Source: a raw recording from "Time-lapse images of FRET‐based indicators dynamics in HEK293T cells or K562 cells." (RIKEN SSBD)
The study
Clustered protocadherins are cell-surface adhesion proteins involved in neuronal self-recognition. The collection tests FRET indicators of protocadherin binding between cells, comparing original with optimized linkers and matched with mismatched protocadherin pairs. Two separately transfected live human HEK293T populations were mixed and imaged 24 h later on an Olympus FV1000 confocal.

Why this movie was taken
It is one of several recordings of the matched γB2 pair with original (pre-optimization) linkers. One population expresses mouse γB2 with the donor mTurquoise2 in extracellular domain EC1, the other γB2 with the acceptor Venus in EC5; both lack the intracellular domain. Both panels show the same 27.6 x 7.2 µm field at a cell-cell contact: top, cyan, donor (405 nm excitation); bottom, yellow, acceptor excited directly at 515 nm, not a FRET channel. One plane, 60x, 60 frames about 1.06 s apart, 0 to 62.6 s. Between frame 10 (9.5 s) and frame 11 (10.7 s) a brief 515 nm pulse was aimed at an undrawn 2.8 µm circle, about 70% from the left and 60% from the top of each panel, to bleach Venus. Donor brightening there would indicate FRET. Images are lightly smoothed and enlarged 3x, with fixed contrast per channel and no drift or fading correction.

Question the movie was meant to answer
Does donor brightness in the targeted spot change after the pulse, and how do both channels behave there and elsewhere along the contact over time?

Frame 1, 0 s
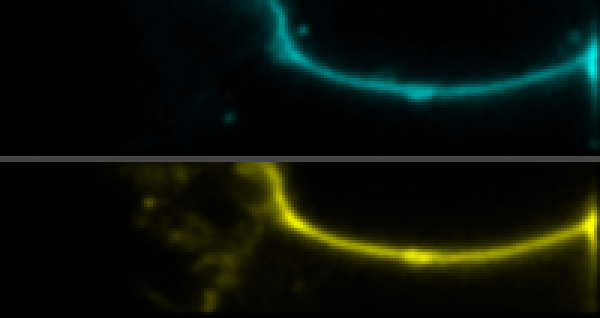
Two HEK293T cells are holding on to each other through protocadherin γB2, with donor-tagged molecules on one cell meeting acceptor-tagged molecules on the other. Structural work on clustered protocadherins shows that matched partners bind head to tail through EC1-EC4, so EC1 of one molecule lies against EC4 of its partner. That should bring mTurquoise2 on EC1 close to Venus on the neighbouring EC5, and cis contacts can then link the pairs into larger zipper-like arrays.

Here both proteins already line the same curved contact continuously, which fits an established adhesion rather than one still forming. Both are richer in a small patch midway along it, at about the spot to be bleached, and at the junction at the contact's far right end. The patch may be a denser γB2 cluster or a fold of membrane. Venus also fills a mesh inside the cell on the lower left, probably newly made protein in the secretory pathway, which marks that cell as the likely acceptor cell. Donor puncta close to the membrane are probably vesicles.

Shared location does not prove nanometre proximity. The pulse will destroy Venus locally; if Venus was draining energy from mTurquoise2, the donor there should brighten.

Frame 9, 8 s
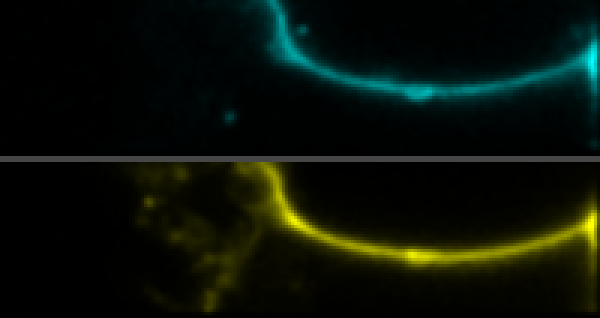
The adhesion stays essentially in steady state, giving the baseline for the bleaching test. Both γB2 populations keep lining the same curved contact, and the patch midway along it holds its place in both channels. A structure this stable over 8 s fits a persistent cluster or membrane fold better than a passing vesicle. It does not show that individual molecules are immobile, since exchange within an evenly labelled contact would be invisible until some Venus is bleached.

Venus looks slightly dimmer along the contact, most likely from repeated 515 nm scanning rather than loss of adhesion, so any later donor change must be judged against the unbleached contact.

Inside the cells there is modest traffic. The donor punctum near the right-hand junction weakens and becomes indistinct, probably a vesicle leaving the focal plane, while two other donor puncta stay put. The Venus mesh shifts only slightly, as secretory membranes commonly do.

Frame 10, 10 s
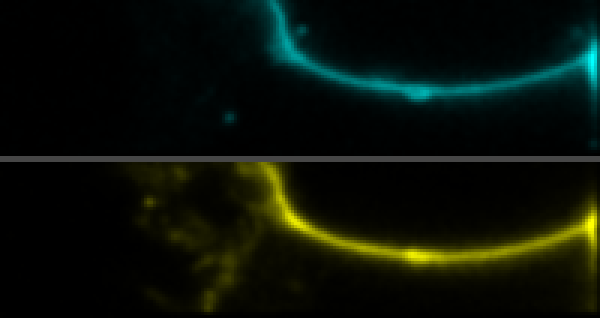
The contact is still at steady state, and this is the last look at it before the bleaching pulse. Venus remains bright in the patch midway along the adhesion, so the acceptors there are still intact and any energy transfer from mTurquoise2 should still be operating. Donor-tagged γB2 shows no clear change in the patch, along the rest of the contact or at the far right junction, so a donor rise in the next frame would stand out against a flat baseline.

Inside the probable acceptor cell, the strands of the Venus mesh shift slightly, as expected of secretory membranes, with no visible delivery to the contact. The two distinct donor puncta hold their positions. A faint donor signal also persists near the right-hand junction, so the punctum I thought was leaving the focal plane may only have dimmed.

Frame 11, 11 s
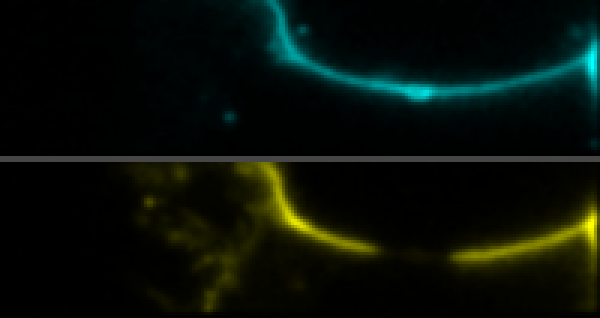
The pulse has removed about nine-tenths of the working Venus along a stretch of the adhesion, and donor-tagged γB2 now shines roughly a fifth brighter along that same stretch. That is what is expected if mTurquoise2 had been losing energy to Venus across the contact and is now released. The rise catches the eye in the dense patch (about 23%), where donor is most abundant, but the thinner contact on either side within the dark stretch also rises by about 16%. The unbleached contact beyond changes by only about 1%, so a general intensity change is unlikely. It is still only one frame, and two artefacts remain: YFP variants can photoconvert into a cyan-emitting form, and some cyan proteins brighten by 10-15% after YFP-wavelength light alone [PMC3072413].

The donor line runs unbroken through the gap, so the cells have not separated; the acceptor proteins are probably still bound but dark. The remaining Venus is a similarly small fraction in the patch and beside it, so bleaching was no less complete where γB2 is densest. The gap's narrow edges give no sign of rapid exchange within about a second.

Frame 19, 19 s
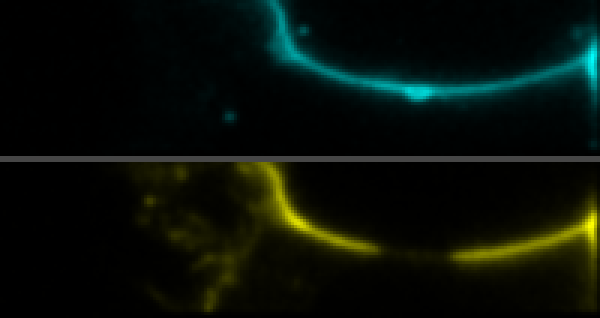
The bleached stretch of the adhesion stays almost empty of working Venus over these 8 s, and its edges remain in place and no broader. The faint acceptor signal across the gap does rise slightly, from about 7% to 10% of its level before the pulse. That could be a small mobile pool of γB2, or Venus recovering from a reversible dark state, since fluorescent-protein photoswitching is known to produce a small fast recovery of this kind [PMC4169462]. Freely diffusing membrane proteins would typically have blurred edges like these within seconds. Most acceptor-tagged γB2 is therefore probably held by trans partners and the surrounding lattice. Because both constructs lack the intracellular domain, direct tethering through that tail cannot explain this slow exchange.

Donor-tagged γB2 keeps its raised brightness without decay, in the patch and through the rest of the dark stretch. With nearly all acceptors there still dark, mTurquoise2 has little to be quenched by, whether or not individual partners stay paired. Persistence rules out a one-frame fluctuation, but it cannot exclude photoconverted Venus, which could persist too.

Away from the gap, the donor contact changes little and the punctum beside the right-hand junction becomes distinct again, probably coming back into focus. The acceptor cell's Venus mesh shifts modestly without visibly refilling the gap.

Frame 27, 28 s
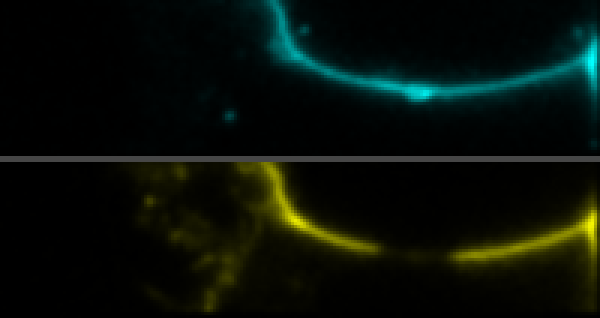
The adhesion keeps its bleached γB2 in place: about 17 s after the pulse, intact Venus has still not visibly refilled the gap. Both edges stay stationary and no broader, and the faint acceptor trace between them has levelled off near a tenth of its original strength. The gap is roughly 3.8 µm wide at half depth. For comparison, another cadherin, LI-cadherin, diffuses at about 0.4 µm²/s when free and still at 0.12 µm²/s when held in cell contacts [PMC3478510]. Even the slower rate would have spread these edges by about 2 µm by now, so most acceptor γB2 here must be moving much more slowly, probably because trans and cis contacts hold it in an array.

Donor-tagged γB2 in the dark stretch remains bright, without a clear rise or fall. This matches the acceptor behaviour: with little fresh Venus arriving, mTurquoise2 would not be quenched again. Photoconverted Venus trapped in the same array would look similar, however.

The unbleached contact and the donor puncta, including the one near the right-hand junction, stay in place. Only the acceptor cell's Venus mesh shifts slightly, with no visible delivery to the gap.

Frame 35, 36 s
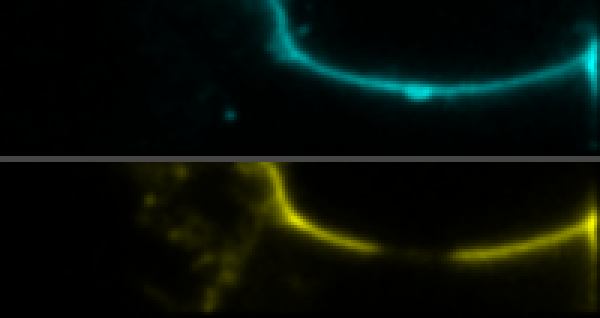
The adhesion still holds its bleached γB2 in place. About 25 s after the pulse, both edges of the dark stretch have neither crept inward nor measurably broadened, and only the same faint Venus trace crosses it. Any broadening is small enough to put acceptor γB2 diffusion near 0.001 µm²/s or below, roughly a hundred times slower than LI-cadherin in cell contacts [PMC3478510]. That fits molecules held in a trans- and cis-linked array, although this movie does not show the array itself. Tomography of the related γB4 lacking its intracellular domain does show ordered zigzag arrays between cells [PMC11830823].

Donor-tagged γB2 in the patch holds its raised level, about a quarter above its own baseline, with only frame-to-frame flicker. There is no decline, so neither donor fading under repeated 405 nm scanning nor renewed quenching is evident, and Venus has not returned.

The donor punctum beside the right-hand junction, sharp at 28 s, blurs into the junction by about 35 s, probably a vesicle leaving focus or moving against the membrane. The punctum near the other end of the contact stays put.

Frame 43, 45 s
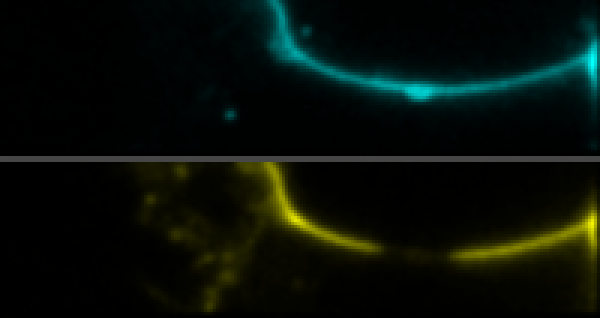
The adhesion is still holding its γB2 in place. About 35 s after the pulse, the acceptor-depleted stretch keeps both edges, and the same faint Venus trace crosses it. Any shift at the left edge is too small to call recovery. Neither lateral diffusion nor delivery from the acceptor cell's secretory mesh has visibly replaced the bleached molecules. This favours a largely immobile acceptor pool, probably held by trans and cis contacts, though crowding in the narrow cleft could also slow exchange.

Donor-tagged γB2 stays raised throughout the dark stretch, by about a quarter in the patch and 15-18% in the thinner contact beside it. The patch was donor-rich before bleaching, so outshining its neighbours is not itself evidence of FRET; the rise of each stretch above its own baseline is. Because the thin contact in the gap shares that rise, donor release is not a peculiarity of the dense patch.

At the right-hand junction both proteins begin to dim together, and the donor punctum there can no longer be told apart from it. A joint loss most likely means the junction is shifting in focus or out of view, rather than one protein leaving.

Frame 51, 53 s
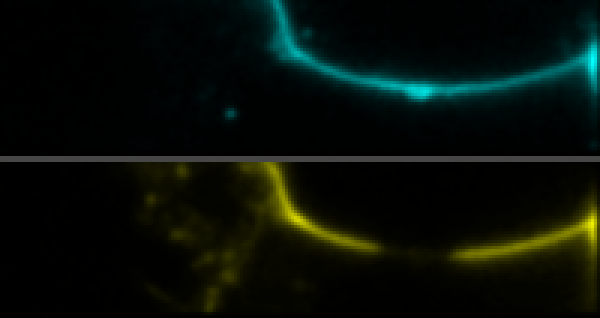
The contact stays locked in its post-bleach state. About 42 s after the pulse, the gap in working Venus has the same edges, and the faint trace across it has not strengthened, even allowing for the slow Venus fading along the unbleached contact. A γB2 pool diffusing at about 0.1 µm²/s should by now have largely re-entered a gap this size, so little of the acceptor γB2 here can be freely mobile. Most is probably held by trans and cis contacts.

Donor-tagged γB2 still forms an unbroken line through the gap, and the dense patch keeps its shape and place, so the adhesion itself is intact. Its raised brightness only flickers. With no fresh acceptor arriving, no renewed quenching is expected, so this steadiness adds no independent support for FRET.

The right-hand junction keeps dimming in both channels, consistent with a change of focus or position. The donor punctum that sat beside it is no longer distinct, and the one near the other end of the contact has dimmed. The punctum inside the probable acceptor cell persists and is somewhat brighter than before the pulse. The acceptor cell's mesh barely shifts.

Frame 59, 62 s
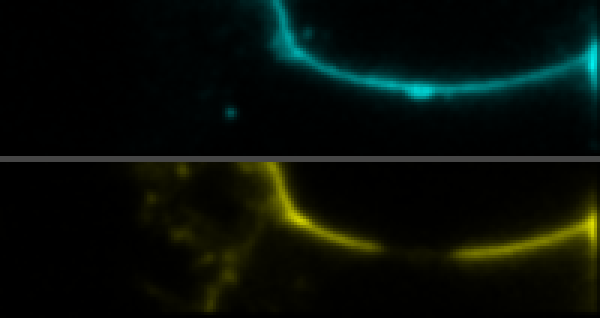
The adhesion ends the recording much as the pulse left it, with γB2 still lining the whole contact but most acceptors in one stretch dark. After about 51 s, the edges of the Venus gap have hardly broadened and the faint trace across it has not grown since its small early rise, so neither lateral exchange nor secretory delivery has visibly renewed the acceptor pool. Trans and cis binding probably hold it, but without an unbound control, crowding in the cleft remains possible. Only the acceptor's mobility has been tested here; the donor could be exchanging unseen.

Donor-tagged γB2 in the dark stretch remains about a fifth brighter than before the pulse. Just outside the gap, donor has crept up by about another 5% since the pulse while Venus there lost about another 7%. That would be expected if repeated scanning slowly removes acceptors and releases more donor, though the effect is small.

The abrupt donor rise across the bleached stretch therefore remains the main evidence for FRET. It fits matched γB2 binding, but a mismatched pair and donor-only cells are needed to exclude photoconverted Venus or donor photoactivated by the pulse.

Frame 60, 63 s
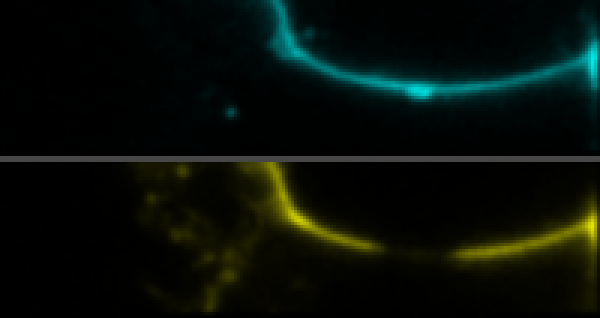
The adhesion does not visibly change over this last second, so the system ends in the state the pulse created. Donor-tagged γB2 still forms an unbroken line between the cells, and the small differences in the dense patch and just beside it are no larger than earlier flicker. Acceptor γB2 shows the same dark stretch, its edges still distinct and only a faint Venus trace across it about 52 s after the pulse. The acceptor cell's Venus mesh shifts slightly without visible delivery to the contact.

The two channels thus answer the question differently. Venus loss was local and, after a rise of only a few per cent, essentially unrecovered, which points to slow acceptor exchange, probably through trans and cis binding. The donor rose abruptly along the whole bleached stretch, by about a fifth, and then held roughly steady. If all of that is FRET, transfer efficiency averaged roughly 17-19%. Whether some of it is Venus photoconversion or donor photoactivation still needs controls.

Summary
Two HEK293T cells adhere through protocadherin γB2. From other structural work, matched molecules bind head to tail [PMC5106212], which should bring mTurquoise2 on one cell near Venus on the other. From 0 to 9.5 s both proteins lined one curved contact, enriched in a patch midway and at the right-hand junction. The pulse then removed over 90% of working Venus at the centre of a gap about 3.8 µm wide, while donor-tagged γB2 brightened along that stretch by 10.7 s. The donor line stayed continuous, so the adhesion survived and the acceptors were darkened rather than pulled away. Venus in the gap crept from about 7% to 10% of its original level within about 8 s, then stayed flat, and the donor held its raised level, with flicker. Acceptor γB2 therefore exchanged slowly, probably because trans and cis contacts hold it. Unbleached Venus faded by about a tenth, most likely from scanning. From about 40 s the right-hand junction dimmed in both channels, probably shifting in focus or out of view. The Venus mesh in the lower cell, probably secretory membrane, rearranged without visibly supplying the gap.

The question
Largely answered for this contact. Donor brightness in the bleached stretch rose by about 20% between frames 10 and 11 (9.5 and 10.7 s), just as Venus was lost, and stayed raised to 62.6 s. The rise was about 23% in the dense patch and 16% in the thinner contact beside it, against about 1% in the unbleached contact. This fits FRET between matched γB2 molecules, with an apparent efficiency of roughly 17-19%. Just outside the gap, donor then rose slowly by about another 5% as Venus there kept fading. Venus in the gap did not recover beyond its small early step (frames at 11, 28, 53 and 63 s). Two other matched recordings with these linkers gave rises of 15-16%. Photoconverted Venus, or donor photoactivated by the pulse [PMC3072413], remains possible, and the effect of linker design cannot be judged from this recording alone.

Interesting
1. Acceptor γB2 hardly exchanges although it lacks the intracellular domain; edge broadening suggests diffusion near 0.001 µm²/s or below, against 0.12 µm²/s for LI-cadherin in contacts [PMC3478510]. Extracellular binding may immobilise it; cleft crowding is an alternative. The lack of recovery is clear, its cause moderately likely. Test: longer recovery at contacts and on free membrane, with trans- or cis-binding mutants.

2. A donor punctum lies inside the probable acceptor cell, almost on top of a Venus-labelled spot, and both persist to 63 s. The donor punctum moves about 0.2 µm, mostly with the surrounding cell, and its peak brightens by roughly 40%. The acceptor cell may have internalised its neighbour's γB2 with its own. Equally bright Venus spots nearby carry almost no donor signal, which argues against simple Venus crosstalk. Confidence is low: autofluorescence, focus or a donor-cell process could explain it. Test: singly transfected controls, endosome markers and endocytosis inhibitors.

3. The γB2-rich patch keeps its place throughout. It may be a dense adhesive cluster or folded membrane. Persistence is clear, structure uncertain. Test: a neutral membrane dye, z-stacks and electron microscopy, plus a cis-interaction mutant.

